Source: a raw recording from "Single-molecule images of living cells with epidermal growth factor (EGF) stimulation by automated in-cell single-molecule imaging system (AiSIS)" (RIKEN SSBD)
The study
An automated microscope finds, focuses and images serum-starved CHO-K1 (Chinese hamster ovary) cells expressing human EGF receptor tagged with GFP (EGFR-GFP), while a robot adds EGF or mock solution to wells of a 96-well plate.

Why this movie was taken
It is one of a series with one short movie per well from the inner 60 wells (33 available), collected to record receptors at single-molecule level across a plate. This well's treatment (EGF dose or mock) and the time since addition are unknown; no addition is recorded during the movie. Grey is EGFR-GFP in the basal plasma membrane, seen by TIRF with 488 nm light. A spot can be one receptor, a cluster or unresolved neighbours. One field, 512 x 512 pixels, 0.072 µm per pixel (37 µm across); 100 consecutive frames 33 ms apart, 0 to 3.3 s. Scaled to 8 bits (brightest spots may be clipped; brightness not comparable between movies), lightly smoothed, fixed contrast, no time binning, no photobleaching correction.

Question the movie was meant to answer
How are EGFR-GFP spots distributed on the basal membrane, and how do their positions, brightness and number behave over about 3 s?

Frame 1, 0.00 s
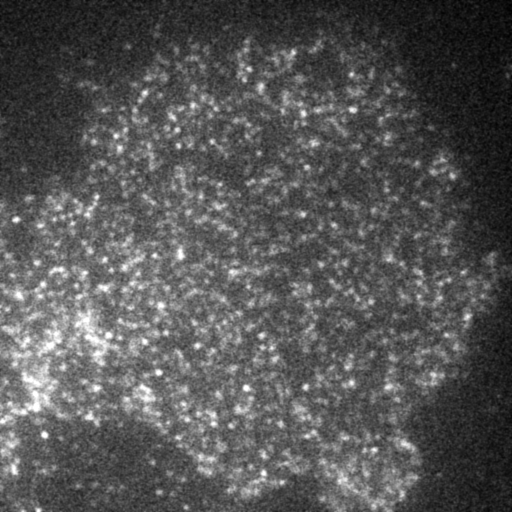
EGFR-GFP is a transmembrane receptor for EGF, seen here where CHO-K1 cells press against the glass. CHO-K1 cells are known to have little or no EGFR of their own, so the tagged human receptor should account for most of the signalling capacity. In other work, unliganded receptors diffuse laterally as monomers and some preformed dimers; EGF favours active dimers that cross-phosphorylate their tails, recruit adaptors such as Grb2, slow down, cluster and enter clathrin-coated pits. The movie probes that behaviour over 3 s through spot position, brightness and number, although this well's treatment is unknown.

At the start, the basal membrane is densely populated. Hundreds of receptor spots cover a broad, rounded cell footprint with lobed margins, while the bare glass around it is nearly empty apart from a few isolated spots. Most spots are dim and of similar size, consistent with one or a few receptors; scattered brighter ones may be clusters, endocytic structures or unresolved neighbours. Receptor signal is denser and patchier toward the left, where spots merge into hazy patches, perhaps because the membrane is closer to the glass, ruffled, or shared with a neighbouring cell. One frame cannot show mobility or whether EGF has bound.

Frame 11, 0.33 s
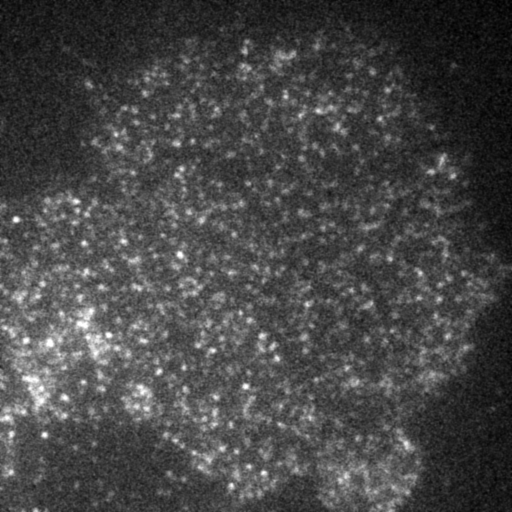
EGFR-GFP splits by mobility, and mobility goes with brightness. Within a third of a second, only about one in five dim receptor spots still has a spot within 0.15 µm of its starting place, against one in twenty expected by chance. Bleaching and crowding add to the mismatches, but diffusion should account for most: published coefficients of 0.11 µm²/s in CHO cells and 0.25 µm²/s in U-2 OS cells imply wandering of roughly 0.4–0.6 µm in this time, about the spacing between spots here (PMC6650801, PMC11701368). By contrast, about two thirds of the brightest tenth stay put, probably as clusters or receptors held in clathrin-coated pits or by the cortex. Elsewhere, bright immobile EGFR clusters sit in coated pits and need no ligand (PMC4648588), so immobility alone does not show that EGF is bound.

The dense patches and cell outline also hold their places, so membrane-glass contact is largely unchanged. Across the footprint, receptor signal falls by about a fifth, most simply because GFP is bleaching; internalization would be unlikely to remove so many receptors this fast. As its surroundings dim, a compact group of spots about 2–3 µm wide near the lower-left margin stands out, perhaps a local adhesion or membrane fold.

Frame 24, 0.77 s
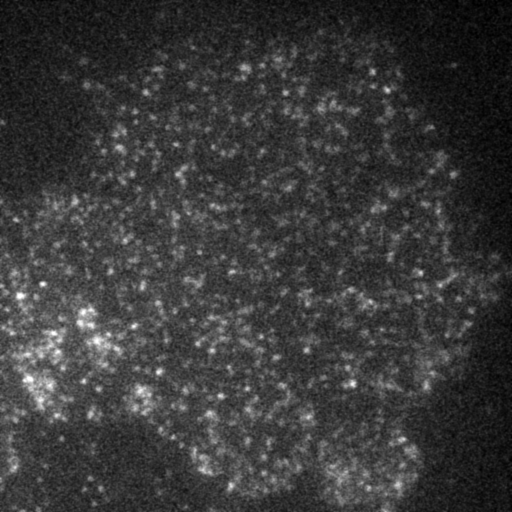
EGFR-GFP keeps the same two mobilities, and its slow population now shows both losses and gains. Dim receptors have again reshuffled across the basal membrane, as expected for continued diffusion. One bright spot near the compact lower-left group has held its position since 0.00 s, so it is confined for at least 0.8 s, perhaps in a coated pit or by the cortex. Other stationary spots fade where they stood. One in the dark gap below the left patches drops by about a third near 0.53 s and is almost gone by 0.77 s, while one in the cell's left half only dims. Loss in stages without visible movement favours bleaching of a few GFPs, though detachment or a short blink remains possible.

In contrast, a spot near the left edge, weakly present at the start, brightens by 0.47 s and stays, probably as more receptors diffuse in and become trapped; a vesicle reaching the membrane is an alternative.

Overall signal keeps falling, now to about 60% of the start, while the dense left patches and compact group stand out slightly more. Folded membrane there might supply less-bleached receptors. The cell outline barely changes, arguing against general detachment.

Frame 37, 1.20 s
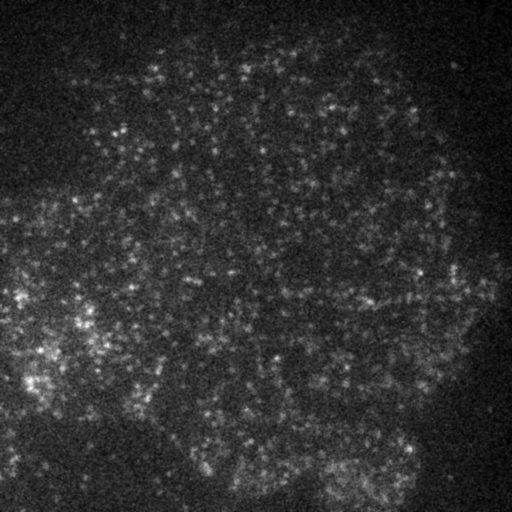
EGFR-GFP is still mixing over most of the basal membrane, but its slower fraction now marks fixed places and shapes. Near the cell's left-centre, a short rod of signal about 1 µm long takes form by 0.83 s and keeps its place and orientation to 1.20 s, while dim receptors around it reshuffle. The rod resolves into a fixed spot at each end, about 0.9 µm apart, so receptors are probably held in two or three adjacent traps; a small membrane fold or tubule is also possible. A row of spots across the right half also stands out, perhaps a longer fold or cortical barrier.

The left-edge spot stays trapped, although its brightness fluctuates. Of its two smaller neighbours, one is gone by 1.00 s and the other loses about a third of its brightness at that time and more by 1.20 s without moving, again compatible with bleaching. The spot beside the compact lower-left group persists but ends as a short chain reaching toward it, either by local movement or as newly arrived receptors line up.

The dense patches dim almost in step with the rest of the cell, as they have from the start, so they show little protection from bleaching so far. The cell outline stays put.

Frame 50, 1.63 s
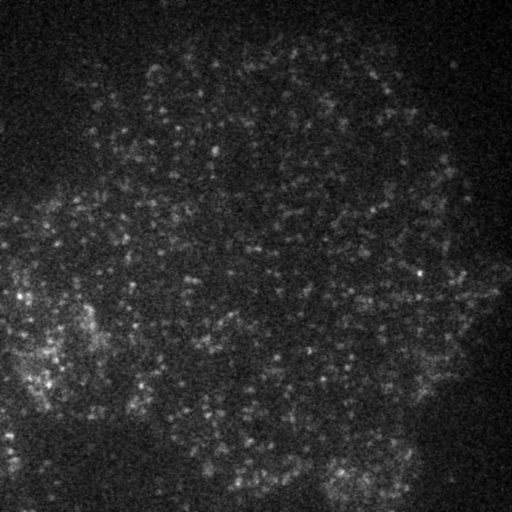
EGFR-GFP still exchanges over most of the basal membrane, while a few sites keep holding receptors. The short rod at left-centre retains its place and orientation, now for about 0.8 s, although the spot at its right end shifts inward or is lost after about 1.20 s; persistent trapping explains this better than chance alignment. The left-edge spot also stays, flickering in brightness. In the upper cell and near the right margin, two spots already fixed in place become more prominent by about 1.50 s, probably because receptors join existing traps, although membrane moving closer to the glass could also brighten them.

The dense left patches lose brightness and break into separate spots, and one changes from a compact pair into an elongated streak. Bleaching plus local receptor rearrangement would suffice; slight membrane reshaping is possible. The chain beside the compact lower-left group dims, but its spots remain at nearly the same places, as expected for a line of neighbouring traps. The right-hand row is patchy in any one frame, yet over several frames it is now at its clearest, running from mid-cell to the right margin. That supports a fold or cortical barrier without showing which. The cell outline is unchanged.

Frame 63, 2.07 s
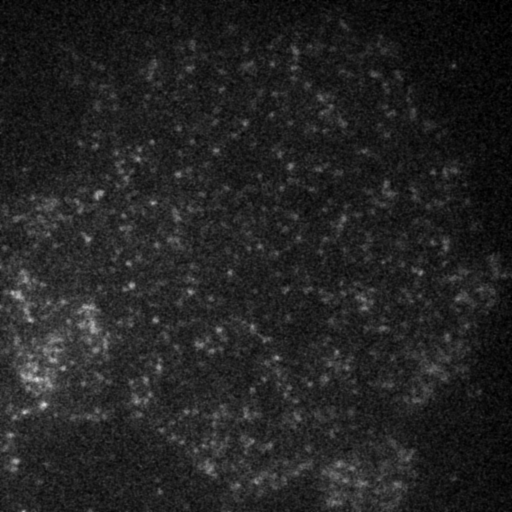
EGFR-GFP stays at some sites are now ending, while others continue. The left-centre rod is still clear at 1.73 s and drops to background within about a frame, by 1.77 s, so it lasted about 0.9 s. Such an abrupt end fits bleaching or release of the last few receptors; a lasting membrane fold is now less likely. The fixed spot near the right margin falls in stages between about 1.80 and 1.97 s to a third of its brightness without moving, which favours bleaching one GFP after another. The left-edge site stays bright, forms an elongated group with neighbours, and dips at 2.07 s, within its usual flicker.

Retention also starts anew: by about 1.93 s, bright spots are present at the upper-left margin and the lower border of the dense patches, and both hold position to 2.07 s. Receptors probably diffuse in and become trapped, though vesicle arrival is possible. The chain beside the compact lower-left group is distinct again at 1.77–1.97 s, as if its traps still hold receptors.

The right-hand row is fainter but still traceable over several frames, so the fold or barrier idea stands. The left streak broadens into haze. The dense regions and cell outline persist as dim receptors keep reshuffling and overall signal falls.

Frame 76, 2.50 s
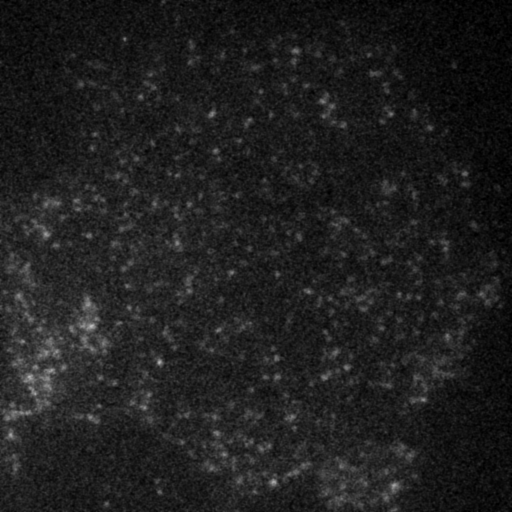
EGFR-GFP continues to be held at some sites while others lose their visible receptors. The left-edge site stays bright at the same place until about 2.43 s, then loses about half its brightness by 2.53 s. Bleaching can end a visible stay while the trap remains, so such durations are minimum estimates.

Just inside the cell from the dense left patches, a spot in the chain beside the compact group keeps nearly the same place and is bright at 2.50 s, probably receptors held in a coated pit or by the cortex. It lies only about 0.6 µm from where the first confined spot of this area stood, so the two may occupy neighbouring traps. A small hooked string of spots in the upper cell also keeps its position. In contrast, the spot at the patches' lower border peaks near 2.13 s, dims by 2.20 s and is lost by 2.27 s, without visibly moving away.

Within the left streak, two bright spots resolve near 2.37 s and are weaker but still discernible at 2.50 s, suggesting receptors rearrange within a lasting dense region. Elsewhere dim receptors keep reshuffling, and the footprint is nearly unchanged.

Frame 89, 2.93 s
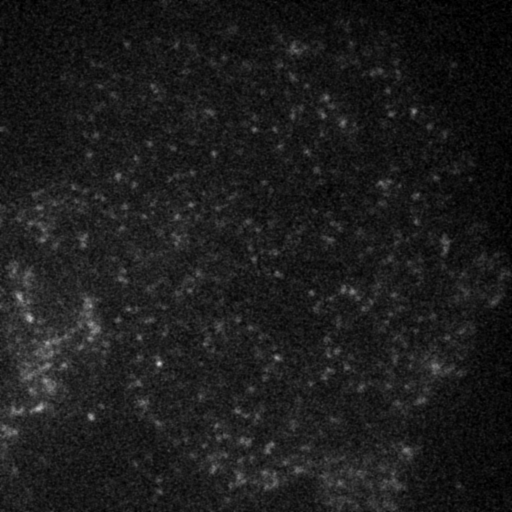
EGFR-GFP remains confined at a few long-lived sites, strengthening the case that traps outlast many of the receptors seen in them. The bright spot just inside the cell from the dense left patches holds its place throughout, as does the string in the upper cell, although brightness shifts among the string's members. That pattern fits receptors exchanging or bleaching at neighbouring traps; coated pits or cortical corrals could provide them, but without a coat marker the movie cannot tell which.

At the lower-left cell border, a short row condenses by 2.57 s into one compact spot that peaks near 2.80 s and stays to 2.93 s, probably receptors captured at one site; dimmer spots had occupied that place since about 0.8 s. Along the left edge, one spot is held from about 2.57 s, and the older left-edge site beside it, dimmer since 2.43 s, still carries a spot that stands out again by 2.93 s, so trapping continues there.

The left streak narrows as its lower haze fades, consistent with bleaching and local redistribution. Dim receptors still reshuffle, and the nearly unchanged footprint argues against cell retraction.

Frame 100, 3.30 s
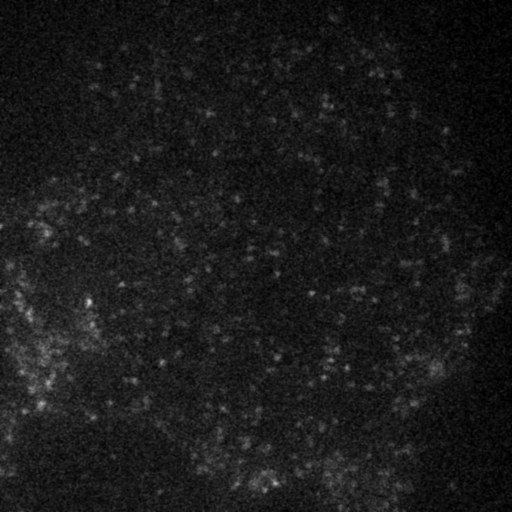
EGFR-GFP is still being concentrated at local sites as the movie ends, even though fewer fluorescent receptors remain. At the upper tip of the left streak, already weakly labelled, one spot strengthens in place from about 3.07 s and stays bright from 3.17 s to the last frames; its small final dip is within the flicker of held spots. Receptors probably gather at a trap. A vesicle approaching the membrane is also possible, but no spreading halo suggests that it fused and released receptors. At the lower cell border, signal also rises against the general fading, and receptors form a rough ring about 2 µm across by 3.27–3.30 s, perhaps at a small protrusion or adhesion edge.

The long-lived spot just inside the cell from the dense left patches dims by 3.00 s but stays at nearly the same place, so confinement continues as its visible content falls. The compact spot at the lower-left cell border loses about half its brightness by 3.03 s. A spot at the patches' lower border persists. The upper-cell string dims but keeps its shape, consistent with bleaching.

Dim receptors keep reshuffling within a nearly unchanged footprint. Over 3.3 s, this membrane combines mobile receptors with local retention, but neither feature reveals whether EGF was present.

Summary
EGFR-GFP sits in the plasma membrane, where diffusion, dimerisation and trapping set which receptors meet. Here, most dim receptors are mobile, while most of the brightest spots are held at fixed sites for a while. At 0.00 s, hundreds of spots cover the basal membrane, with the densest signal at the left. By 0.33 s, only about one in five dim spots still has a spot at its starting place, against two thirds of the brightest tenth, and this reshuffling continues to 3.30 s.

Some sites keep receptors longer. A left-centre rod lasts from about 0.83 to 1.73 s and ends abruptly. The left-edge site has a weak spot at 0.00 s, brightens by 0.47 s, halves after about 2.43 s and still carries signal near the end. Visible stays are therefore minimum trapping times. Receptor signal falls throughout, mostly by bleaching, because the footprint barely changes and many fixed spots fade in place, some in steps. Coated pits or cortical corrals could be the traps, but neither is labelled.

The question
The movie answers this partly. Distribution is clear: spots occupy the whole contact area but are uneven, with dense left patches from 0.00 to 3.30 s. Two mobility classes are supported in every interval. Spots that could be followed for at least a third of a second have a median diffusion coefficient near 0.03 µm²/s, but this favours slow, bright spots; 0.11 µm²/s is reported for EGFR-eGFP in CHO cells (PMC6650801). Brightness fluctuates at held sites, and the left streak's upper tip brightens from 3.07 s. Visible spots fall to about half by 1.63 s and a third by 3.30 s, and overall signal to about 40% and 25%, most simply through bleaching. Crowding, possible clipping and apparent blending of neighbouring frames prevent reading spot brightness as receptor number, and EGF's effect cannot be judged.

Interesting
1. Some sites stay occupied far longer than chance allows. Of 156 bright starting sites, 44 carry a spot in more than half the frames, against 4 of 156 nearby comparison points, and an upper-cell string keeps its hooked shape from about 1.4 s to the end. Refilling of emptied sites is much less certain: 17 of 122 regain a lasting spot, little more than the 11 of 151 comparison points. Confidence is high for retention and low for refilling. Co-image clathrin light chain and actin, perturb each, and use a more photostable label.

2. The dense left patches stay prominent while the surrounding membrane dims, rising from about 1.65 to 2.1 times the rest of the cell. They keep nearly 30% of their starting signal, as does the lower-right lobe, while the cell centre keeps less than 20%. A higher starting density alone cannot explain that. Folded or overlapping membrane, local retention, resupply or weaker illumination away from the centre could. Confidence is high for the pattern and low for the cause. Map the illumination, add a uniform membrane dye, and use FRAP.

3. By 3.27–3.30 s, receptors near the lower cell border form a rough ring about 2 µm across, and signal there rises while the cell fades. It could mark a membrane protrusion, an adhesion edge or a chance arrangement. Confidence is low, because the movie ends there. Record longer at lower laser power with paxillin and actin markers, and see whether rings recur and persist.

